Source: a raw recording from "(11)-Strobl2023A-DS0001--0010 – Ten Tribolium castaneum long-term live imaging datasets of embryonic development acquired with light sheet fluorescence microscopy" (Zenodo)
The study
The authors filmed ten untreated transgenic embryos of the red flour beetle Tribolium castaneum by light sheet microscopy during blastoderm formation, a period of synchronous nuclear divisions. Six express tagged alpha-tubulin only; four also express a tagged histone.

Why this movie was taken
It is one of the six tubulin-only recordings in this reference collection; nobody chose it for a particular event. One living, dechorionated embryo (Ub alpha-tubulin-mRuby2 #2 line, homozygous; line inferred from the paper) is shown in a single panel. Grey is mRuby2-tagged alpha-tubulin (microtubules and free tubulin). There is no nuclear marker, treatment or stimulus. Recording starts about 15-16 h after egg laying (mostly at 20 C); 41 frames, 6 min apart, 0 to 240 min; about 1.29 µm per pixel. Each frame is a z maximum projection from one direction, so depth is lost and the far side is not shown. The long axis is vertical; which end is anterior and which side faces the camera are unknown. The authors adjusted intensity, possibly per time point, so brightness is not quantitative. The right side is dimmer, probably from one-sided illumination. Bright stationary specks or patches are probably leftover autofluorescent chorion. Time stamp and scale bar are blacked out.

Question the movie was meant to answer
How does the tubulin signal change in its form and distribution across the visible surface during blastoderm formation, and when?

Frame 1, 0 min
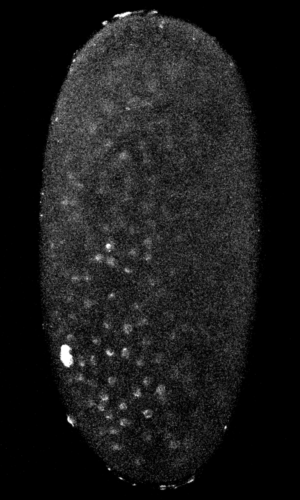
This beetle egg is almost certainly still a syncytium, with many nuclei sharing one cytoplasm around a yolk-rich interior. In Tribolium and other insects, early nuclei divide without cytokinesis. Each travels with its own island of cytoplasm and microtubules, together called an energid, and most reach the cortex before further near-synchronous divisions and cellularisation produce the blastoderm. Centrosomes organise interphase microtubules into asters around each nucleus; at mitosis these are rebuilt into a spindle, then disassembled. Because mRuby2-alpha-tubulin labels both polymer and free subunits, a compact signal suggests concentrated microtubules or tubulin-rich cytoplasm, while haze suggests dispersed tubulin. The recording follows how these states alternate across the surface, with no nuclear marker to time mitosis directly.

At the start, energids appear to lie at or near the surface, sparsely and unevenly. Toward one pole, dozens of separate tubulin foci stand out, a few of them rings with dark centres, as expected if microtubules surround a nucleus that excludes tubulin. Toward the other pole there are only faint, broad patches. Those energids may be deeper, or at another cell-cycle phase if division sweeps along the egg as a wave; one frame cannot separate these. Weaker illumination may hide foci on the dim flank. No cell outlines or clear spindles are resolved.

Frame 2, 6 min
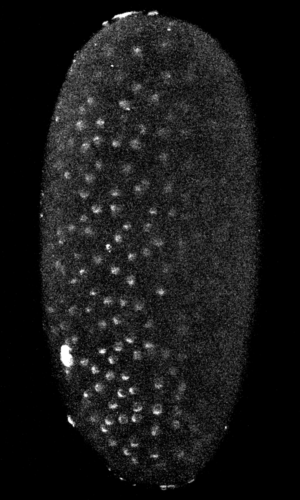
The energids across most of the better-lit surface now hold concentrated tubulin, so the pole that lagged at 0 min has largely caught up. Where there were only faint patches, dozens of discrete foci now stand out. Near the opposite pole, the foci are more numerous and many have sharpened into rings or cups around a dark centre, probably interphase nuclei excluding tubulin while microtubules gather around them.

Many cups are brightest on the side facing the nearer pole. A centrosome-based aster on one side of each nucleus could produce this, perhaps in energids that are moving, but the shared orientation could also be partly optical.

The quick change over such a large area favours near-synchronous microtubule reassembly, running slightly later toward the lagging pole, perhaps after a division. Energids rising from the yolk could contribute. No spindles or separating daughters are resolved, so a division is not shown.

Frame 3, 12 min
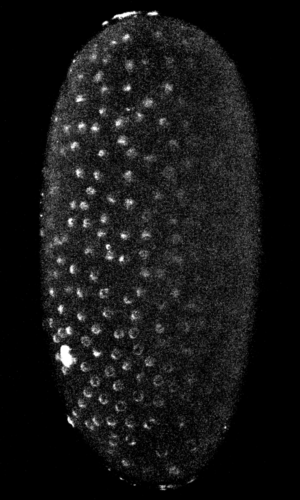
The energids nearest the leading pole seem to be moving deeper into interphase. Their compact tubulin cups have opened into larger, thinner, more complete rings around wide dark centres, as expected if nuclei swell after mitosis while microtubules spread from a centrosomal focus around the nuclear envelope. This strengthens the interphase reading, although the division before it was not seen.

Mid-egg energids now form cups and partial rings, much as those near the leading pole did at 6 min, while those toward the lagging pole remain mostly compact but stand out more clearly. This gradient supports one cycle sweeping along the egg with a lag of several minutes.

The energids are also more evenly spaced, and more are visible along the better-lit flank. They probably spread by microtubule-based spacing or rise into the cortex, but individuals cannot be matched confidently across six minutes. Many rings are now brighter toward that flank as well as the pole, so illumination may explain part of their asymmetry.

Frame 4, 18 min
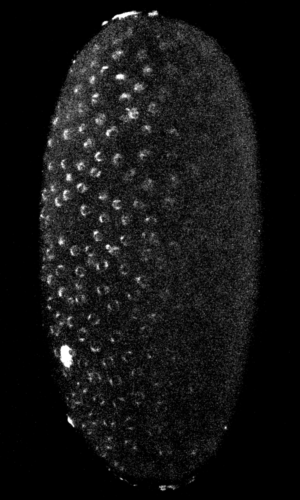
The energids in the lagging half are now entering the open-ring stage of interphase, carrying the cycle wave farther along the egg. Most were compact tubulin foci at 12 min; many are now crescents or rings around a dark centre, as expected if nuclei enlarge and microtubules extend around them. A few dense foci persist nearer the lagging pole, so local timing still varies.

Energids at the leading pole have moved on to another state: their broad rings have given way to faint, broken arcs and small specks. Their perinuclear microtubules are probably thinning and rearranging, perhaps with centrosomes separating before the next mitosis. However, no spindles are resolved, and sinking or poorer focus could also weaken the rings.

Many crescents are strongest toward the better-lit flank, so their shared orientation remains weak evidence for centrosome position. The energid pattern has also shifted while the surface debris stayed put, suggesting cytoplasmic or cortical movement inside the egg.

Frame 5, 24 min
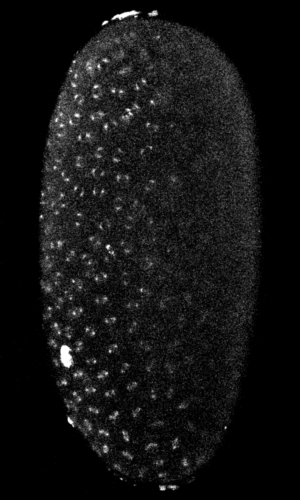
The energids now appear to be entering mitosis, with the leading pole ahead. In the lagging half, the single-sided tubulin crescents of 18 min have given way to pairs of small foci on opposite sides of a dark centre about as wide as the earlier rings. This is what separated centrosomes flanking a still-intact nucleus would look like in prophase, as perinuclear microtubules shrink back and the asters sharpen. The pairs point in varied directions, so they are not simply a lighting effect.

Toward the leading pole, the faint arcs and specks have become brighter, closer-set doublets and short bars, probably early spindles, with unlabelled chromosomes accounting for the narrow dark gap. This supports the earlier suggestion of centrosome separation there and weakens the sinking or defocus explanation. Anaphase or newly separated daughters could also give doublets; without a nuclear marker, the exact stage remains uncertain and completed division is not shown.

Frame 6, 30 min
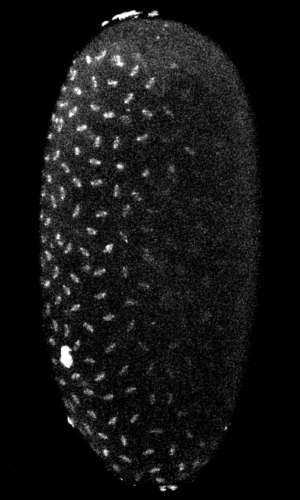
The energids have assembled mitotic spindles almost everywhere they can be resolved. In the lagging half, the two tubulin foci that flanked a dark centre at 24 min are now joined into single thick bars, many brightest at their ends. The nuclear envelope has probably become permeable or broken down, letting microtubules from the two centrosomes fill the former nuclear space and capture chromosomes. Going from separated asters to full spindles took no more than six minutes.

Most spindles lie along the surface, pointing in varied directions, so their daughters should spread within the cortical layer; the shorter, rounder ones may be tilted.

Toward the leading pole, the earlier doublets have become slimmer continuous bars, still widely spaced. This favours early spindles over separated daughters at 24 min. These spindles may now be nearer anaphase, but metaphase and anaphase cannot be told apart without chromosomes, and no completed division is visible.

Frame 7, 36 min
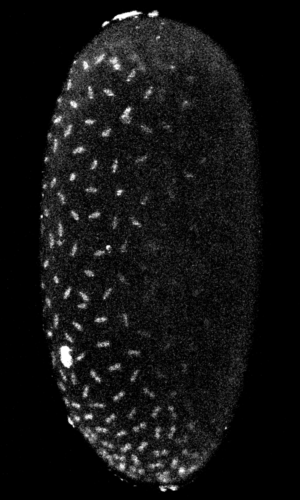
The energids are being carried toward the leading pole while still in mitosis. In the lagging half, spindles stay thick and intact, many keeping their orientation, yet the array slides poleward by tens of micrometres in six minutes, apparently farthest around mid-egg, while surface debris stays fixed. This strengthens the 18 min suggestion of internal flow. Spindles moving together point to bulk transport of cytoplasm rather than each spindle crawling; actomyosin contraction or yolk displacement could drive it, but neither is labelled.

At the leading pole, short bars, doublets and rounded foci are now crowded together where slim bars were well spaced. Inflow explains at least part of this. The doublets probably also mark spindles splitting in anaphase or telophase, in keeping with this pole's head start, but daughters cannot be traced to parents.

Elsewhere, spindles have now lasted at least six minutes, slower than their assembly, probably reflecting metaphase to early anaphase.

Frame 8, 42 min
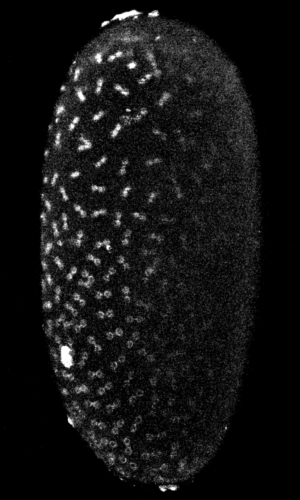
The energids are leaving mitosis in a wave from the leading pole, giving the first clear nuclear division here. In the leading half, single spindles have become pairs of small tubulin rings, many keeping the parent spindle's orientation: reformed daughter nuclei probably exclude tubulin while microtubules regrow around them. Mid-egg, linked doublets and dumbbells suggest telophase. Toward the lagging pole, spindles persist after about 12 minutes, many longer and dimmed at the middle, as expected when anaphase separates chromosomes. No cell boundaries form, consistent with nuclear division without cytokinesis.

The internal flow has reversed. Division figures recognisable by orientation have moved back toward the lagging pole, by about 40 µm in the leading half and only 4–15 µm from mid-egg onward, where they also drift toward the dim flank. The leading pole is less crowded, so the earlier crowding was largely inflow. In Drosophila, nuclei make a similar damped excursion toward the poles after the mitotic wave and partly move back (PMC8641897); here cell-cycle-linked cortical contraction or elastic recoil is a guess.

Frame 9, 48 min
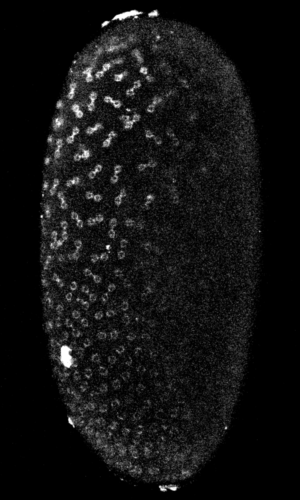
The energids have now carried nuclear division through the lagging half. Nearly every resolvable spindle there has become a dumbbell: two small tubulin rings joined by a bright bridge, often along the parent spindle's axis. The rings probably outline reforming daughter nuclei that exclude tubulin. The bridges fit telophase midzones, the leftover overlapping spindle microtubules that hold daughters apart. Spindles that persisted about 12 minutes were thus remodelled within six, and no cell boundaries appear between daughters.

Around mid-egg, many bridges have gone or thinned. Toward the leading pole, the daughters are now wider, fainter, more evenly spaced rings whose pairing is often hard to recognise. This suggests nuclear swelling and interphase spacing, perhaps as neighbouring asters push apart, and confirms the wave's direction.

The flow has reversed again. Recognisable figures in the lagging half and mid-egg have shifted by up to about a spindle length toward the leading pole and better-lit flank, while surface specks stayed fixed. Such back-and-forth motion fits transient contraction and recoil better than steady streaming, though the driver remains unlabelled.

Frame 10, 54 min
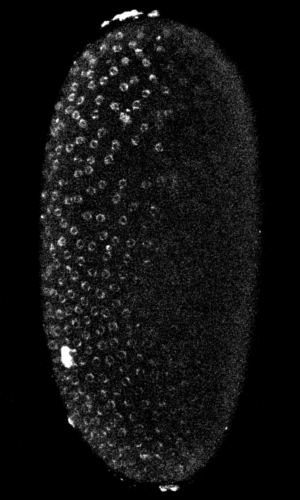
The energids in the lagging half have finished dividing and returned to interphase. The bright bridges that joined nearly every pair at 48 min are gone, so the telophase midzones were probably dismantled within six minutes. The daughters now stand apart as single tubulin rings, as expected when nuclei swell and asters, no longer held by the midzone, push neighbours apart. Many former partners can no longer be paired confidently, and no cell boundaries have appeared.

Many of these rings carry one bright arc, and a few have two patches on opposite sides. The arcs face varied directions, so they probably mark centrosomes, some perhaps already duplicated and separating.

Toward the leading pole, the faint even rings of 48 min have become rings with a strong arc on one side. This half is therefore further into interphase, with its perinuclear microtubules concentrating near the centrosomes, and shows no sign of prophase yet. The lag between the two halves has persisted through division into the new interphase. In parts of the lagging half the daughters seem to have been carried a further 10–25 µm toward the leading pole, so the forward flow probably outlasted telophase.

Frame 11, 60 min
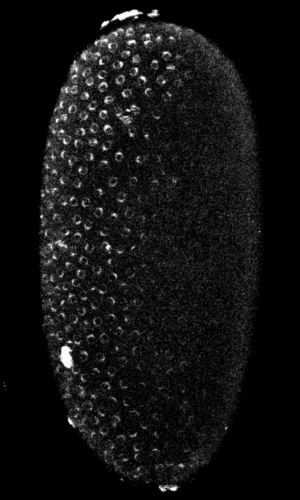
The energids are still in interphase, now with their microtubules gathered mostly on one side of each nucleus. In the lagging half, the compact, fairly even rings of 54 min have widened around larger dark centres, and many carry one bright crescent. Swelling nuclei and microtubule growth from a centrosomal region would produce this. The crescents face varied directions, so lighting alone cannot explain them; most centrosome pairs have probably not yet moved to opposite sides.

Leading-half energids also carry clear one-sided arcs rather than the doublets or bars of their 24 min state. Neither half is near prophase, so this interphase is still young.

The internal flow has turned again. From mid-egg through the leading half, recognisable rings have moved together by roughly 30 µm toward the lagging pole while surface specks stayed fixed. This return flow probably helps explain why energids are now more numerous and evenly spread near the lagging pole, alongside aster-based spacing. The pattern fits a recoil that follows the forward surge of mitosis, although the force behind it is not labelled.

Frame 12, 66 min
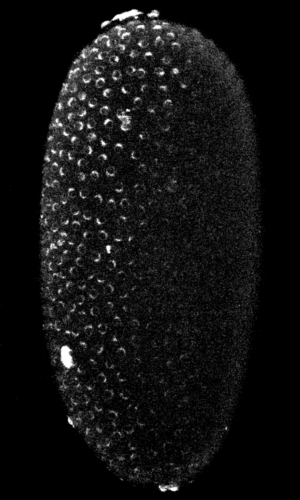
The energids remain in interphase, and their microtubules are polarising further. In the lagging half, many fairly complete tubulin rings have become a strong crescent with a faint opposite side. Several recognisable crescents face the same way as at 60 min, one up and its neighbour down, so they are probably lasting nucleus-associated arrays anchored by centrosomes rather than lighting effects. Few opposed pairs and no convincing spindles are visible, so most centrosomes probably have not finished separating.

The lagging half now resembles its 18 min state instead of the prophase-like doublets of 24 min, so this nuclear cycle already exceeds 42 minutes. Leading-half energids also still carry arcs. A longer interphase could explain this, as later syncytial cycles lengthen in Drosophila.

Over most of the lit surface, recognisable energids have drifted about 5–15 µm toward the lagging pole together, fastest around mid-egg. This continues the return flow of 60 min at a lower speed, as a relaxing cytoplasm or cortex would behave.

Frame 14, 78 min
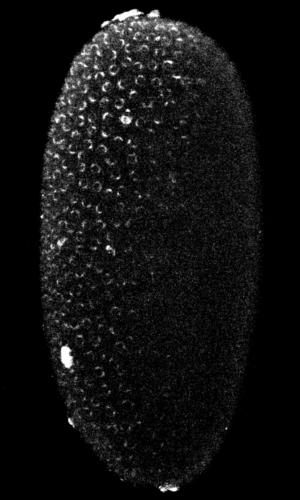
The energids are still in interphase, and their nucleus-associated microtubules are stable even as the cycle lengthens. In the lagging half, several recognisable crescents keep the same facing for the whole 12 minutes while drifting together by roughly 10 µm toward the lagging pole. This is slow, coherent flow that is dying away, without the large reversals seen around mitosis.

Many crescents have spread into thinner arcs around wide dark centres, probably because perinuclear microtubules are extending or thinning around enlarged nuclei. A few rings are bright on two sides, so some centrosomes may have begun separating, but opposed foci are not general and no convincing spindle field has formed. In the leading half, arcs are fainter and more broken, perhaps as arrays shrink before mitosis; the loss could also be optical.

Neither half has regained its 24 min state, so the cycle exceeds about 54 minutes. That supports a longer interphase, perhaps from slower accumulation of mitotic activators.

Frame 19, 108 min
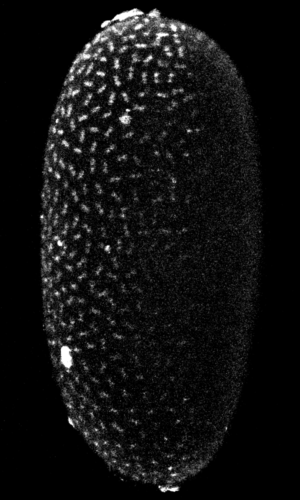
The energids have gone through another mitotic entry, and many are now dividing. Between 78 and 90 min their perinuclear crescents thinned to weak rings and specks, probably as interphase arrays were dismantled. A few bars, probably early spindles, are visible near the leading pole by 90 min; by 96 min short spindles had formed in both halves, and by 102 min many were longer.

In the lagging half, several bars are now dimmer across the middle, suggesting anaphase. Mid-egg and leading-half energids more often form doublets or small branched figures, probably later anaphase or telophase, so the wave keeps its direction.

Lagging-half spindles first fill the field 66 minutes after their 30 min counterparts, giving a cycle of about 66 minutes. Spindles again last about 12 minutes, so the extra time was spent mainly in interphase.

Mitotic flow has resumed across the whole lit surface. The spindle array moved together toward the leading pole by about 4–15 µm between 96 and 102 min and a further 13–31 µm by 108 min, fastest around mid-egg, while surface specks stayed fixed. The surge repeats the direction of the previous mitosis but is smaller and more gradual.

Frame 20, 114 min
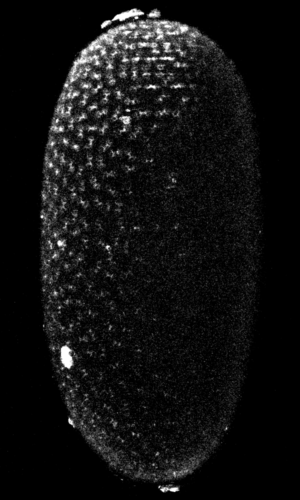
The energids in the lagging half have gone from anaphase to telophase within six minutes. Most of the solid bars of 108 min are now dumbbells or small H- and Y-shaped figures: a bright bridge, probably the midzone, ends in cups or faint rings around dark centres, as expected if reforming daughter nuclei exclude tubulin. This supports the telophase reading of the branched figures at 108 min. The state resembles that at 48 min, again 66 minutes earlier. No cell boundaries are resolved between daughters.

In the leading half, the doublets have faded to specks and broken arcs, probably dismantled bridges and early interphase arrays, although weak signal limits the reading.

The surge toward the leading pole has paused. From mid-egg into the lagging half, figures recognisable by orientation have slipped back only about 4–6 µm toward the lagging pole, with a slight shift toward the better-lit flank, while leading-half figures crept about 10 µm the other way. The straight aligned rows that now appear near the lagging pole are more likely a sampling effect on the curved cortex than real spindle alignment.

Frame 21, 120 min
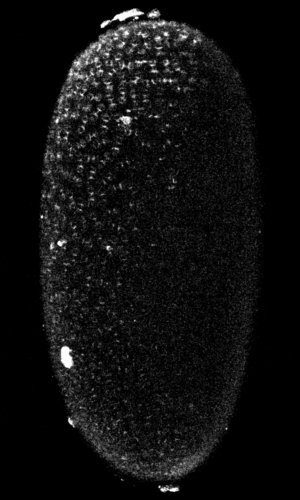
The energids in the lagging half have completed this division and returned to early interphase. Nearly all the bright telophase bridges of 114 min are gone, leaving closely packed small tubulin rings. This suggests that the midzones were dismantled within about six minutes while microtubules regrew around the daughter nuclei, which probably exclude tubulin. A few linked figures persist near the lagging pole, where exit from mitosis is probably latest.

Many rings carry a bright patch, and some have patches on opposite sides. These could be centrosomes, but overlap with neighbouring arrays could also produce them.

The half matches its state at 54 min, again 66 minutes earlier, supporting that cycle length. The rings are now smaller and more tightly packed than then, as expected when each division adds nuclei to the same cortex. No boundaries are resolved between them, so the movie gives no sign of cellularisation yet.

Leading-half energids show only faint specks and arcs, consistent with their head start, though weak signal hides their stage. Crowding makes matching less certain, but between the lagging half and mid-egg the pattern as a whole probably moved roughly 40–50 µm toward the leading pole, a second forward surge like the one at the end of the previous division.

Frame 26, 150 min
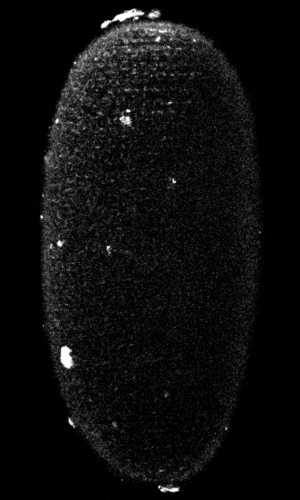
The energids have spent this half hour in interphase, with their perinuclear microtubules first spreading and then becoming less concentrated. In the lagging half, the small patchy rings of 120 min had opened by 126-132 min into wider, cleaner rings and cups around dark centres, as expected when daughter nuclei swell. From 138 min these rings thinned, and by 150 min most are faint outlines in a more even tubulin haze. No spindles or general opposed foci appear.

The strong, lasting crescents of the previous interphase barely developed this time. Arrays may be smaller in these crowded energids, or microtubules may be extending deeper, as they do along nuclei in cellularising Drosophila; pre-mitotic disassembly is also possible. No cell boundaries are resolved. The leading half is too weak to stage.

As after the previous division, the array drifts back toward the lagging pole and then settles. The return begins in the leading half by 126 min, reaches about 18–27 µm in six minutes where it can be followed at 132 min, slows to 6–12 µm by 138 min and then stops. The aligned rows near the lagging pole hold still through this quiet period, as expected from coarse depth sampling of the curved cortex.

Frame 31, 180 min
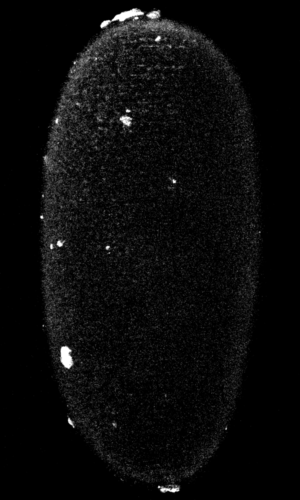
The energids appear to be in a prolonged interphase, with no synchronous division in this half hour. In the lagging half, faint tubulin rings are still recognisable at 156 min, then gradually lose definition; by 180 min only scattered rings and short arcs remain in a fine, fairly even haze. Spindles stood out well here in the last two divisions, lasting about 12 minutes, so a similar round should have been caught even against this weak signal.

Lagging-half spindles filled the field at 96 min, so another 66-minute cycle would have brought them back near 162 min. None has appeared by 180 min, making this cycle longer than 84 minutes and weakening the pre-mitotic disassembly suggested at 150 min.

Microtubules are probably becoming finer, more evenly spread or deeper around crowded nuclei. Most bright surface specks dim much less than the tubulin signal, so display scaling alone is unlikely to explain the fading, although bleaching could add to it. Either another slow syncytial cycle or preparation for cellularisation would fit; no cell boundaries are resolved. The array is nearly motionless, moving no more than about 1 µm in six minutes where it can be followed, so large flows belong to the time around mitosis. The leading half remains unstageable.

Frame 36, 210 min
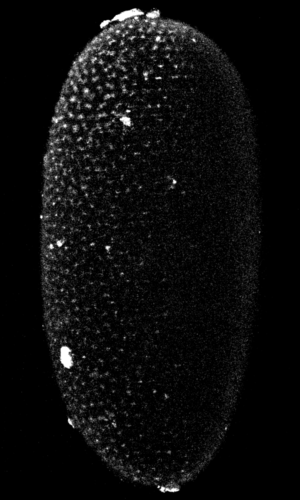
The energids have entered another near-synchronous mitosis. At 186 min the tubulin was still haze; by 192 min small bars and doublets, probably early spindles, had appeared in both halves, and by 198-204 min thicker bars filled the better-lit lagging half. Microtubules were probably rebuilt from dispersed tubulin within about six minutes, so bleaching alone cannot explain the earlier fading.

By 210 min, energids around mid-egg form small branched or linked figures, probably late anaphase or telophase, and those in the leading half mostly specks and doublets. The order across the lagging half has changed: at 192 min spindles already stood near the lagging pole while the lit flank between there and mid-egg was still haze, and that flank now keeps compact bars longest. Mitosis may have started from more than one region this time.

Short spindles last appeared at 96 min, making this cycle about 96 minutes, against 66 before. Mitosis still takes only 12-18 minutes, so interphase lengthened most, as in late syncytial Drosophila cycles. Neighbouring spindles in the lagging half are now about 13 µm apart, against about 16 and 26 µm in the two earlier mitoses. The array hardly moves, by less than about 4 µm in six minutes, so spindle assembly alone does not drive the earlier surges. No boundaries are resolved.

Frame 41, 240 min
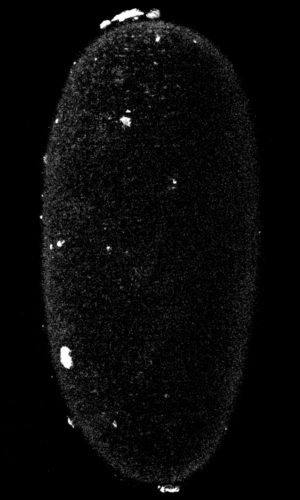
The energids have left their third visible mitosis and entered interphase. In the lagging half, the compact bars of 210 min had become smaller, closely set foci and doublets by 216 min, probably late anaphase or telophase. By 222 min these were weak specks and a few possible rings, lasting longest on the lit flank between mid-egg and the lagging pole, and from 228 min they dissolved into an almost even tubulin haze. Mid-egg and the region around the lagging pole itself cleared earlier, while some specks lingered near the leading pole, so this exit was not the simple pole-to-pole sweep of the first two divisions.

A weak flow accompanied the exit: the array moved toward the leading pole by about 3–8 µm by 216 min and 4–15 µm by 222 min, then nearly stopped. It is slower and later in mitosis than the earlier surges, as expected if crowding stiffens or anchors the cortex, though that is a guess.

After the previous division, clear perinuclear rings grew for about 20 minutes before fading; here that stage is barely visible. Each energid probably now holds a smaller array, or its microtubules extend deeper; fine arrays could also fall below this resolution, and bleaching may contribute.

Similar haze at 180 min preceded another mitosis, so it does not show that divisions have ended. No cell boundaries are resolved, so the recording ends without visible evidence of cellularisation.

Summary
The embryo behaves as a syncytium: nuclei divide in a shared cortex without resolved cell boundaries. Each energid's microtubules alternate between a perinuclear interphase array and a mitotic spindle. Tubulin foci opened into rings by 12-18 min, became opposed foci, probably separated centrosomes, at 24 min, and formed spindles across the better-lit surface at 30 min. Paired daughter rings appeared at 42-48 min, the clearest division. After a longer interphase with one-sided crescents (60-78 min), spindles returned at 96 min, telophase bridges at 114 min and small, crowded rings at 120 min. These faded into haze before a third mitosis from 192 to about 216 min. Spindle onset was therefore separated by about 66, then 96 min, while mitosis stayed near 12-18 min, so interphase lengthened most. Three sister embryos repeat this timing for the intervals they show (about 66-72, then 90-96 min). Exit from the first two mitoses swept from the same pole; the third did not follow that simple order. By 240 min tubulin was nearly even haze, with no visible cellularisation; further division remains possible.

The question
The movie answers this partly. On the better-lit side, the changes in tubulin form and timing are clear to within six minutes: foci (0 min), bars (30 min), linked daughter rings (48 min), rings with one-sided crescents (60-66 min), branched bridges (114 min), small packed rings (120 min), haze (180 min), bars again (198-204 min) and haze (228-240 min). Distribution shifts from sparse, uneven foci to dense, regular arrays, with spindle spacing in the lagging half falling from about 26 to 16 to 13 µm, and later to faint, even signal. It cannot settle the dim flank, the leading half late in the movie, depth, exact mitotic stages without a nuclear marker, or how much late fading comes from bleaching.

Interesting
1. Dividing energids surged toward the leading pole by up to about 60 µm at 36 min, came back by up to about 40 µm at 42 min, went forward again at 48 min, then drifted back through early interphase, while surface specks stayed fixed. The second mitosis repeated the surge and return; the third moved the array by only about 15 µm at most per six minutes, and only at exit. Drosophila nuclei make a similar damped excursion (PMC8641897). Confidence in the motion is high, except for the surge at 120 min, which is probable; confidence in the cause is low. Film myosin and yolk every 30 s, then inhibit myosin.

2. Mitotic exit began at the same pole in the first two divisions, with a lag of roughly 6-12 min. In the third, spindles near the opposite pole were no longer last; the lit flank between there and mid-egg was. A Cdk1 activity wave with a changing origin, or local nuclear density, could explain it. Confidence is high for the first division, moderate later. Combine a histone marker with a Cdk1 sensor, and perturb Chk1.

3. Interphase rings became smaller, then barely visible, over successive cycles, while spindles still assembled from haze at 192 min. Crowding may shrink each array, or microtubules may extend deeper. In a sister embryo apparently one cycle ahead, the haze after its last division lasted beyond 90 min with no further spindles, so the final haze here could mark the end of synchronous divisions. Confidence is moderate that arrays changed, low on why. Use fixed intensity settings, higher-resolution stacks and a membrane marker.

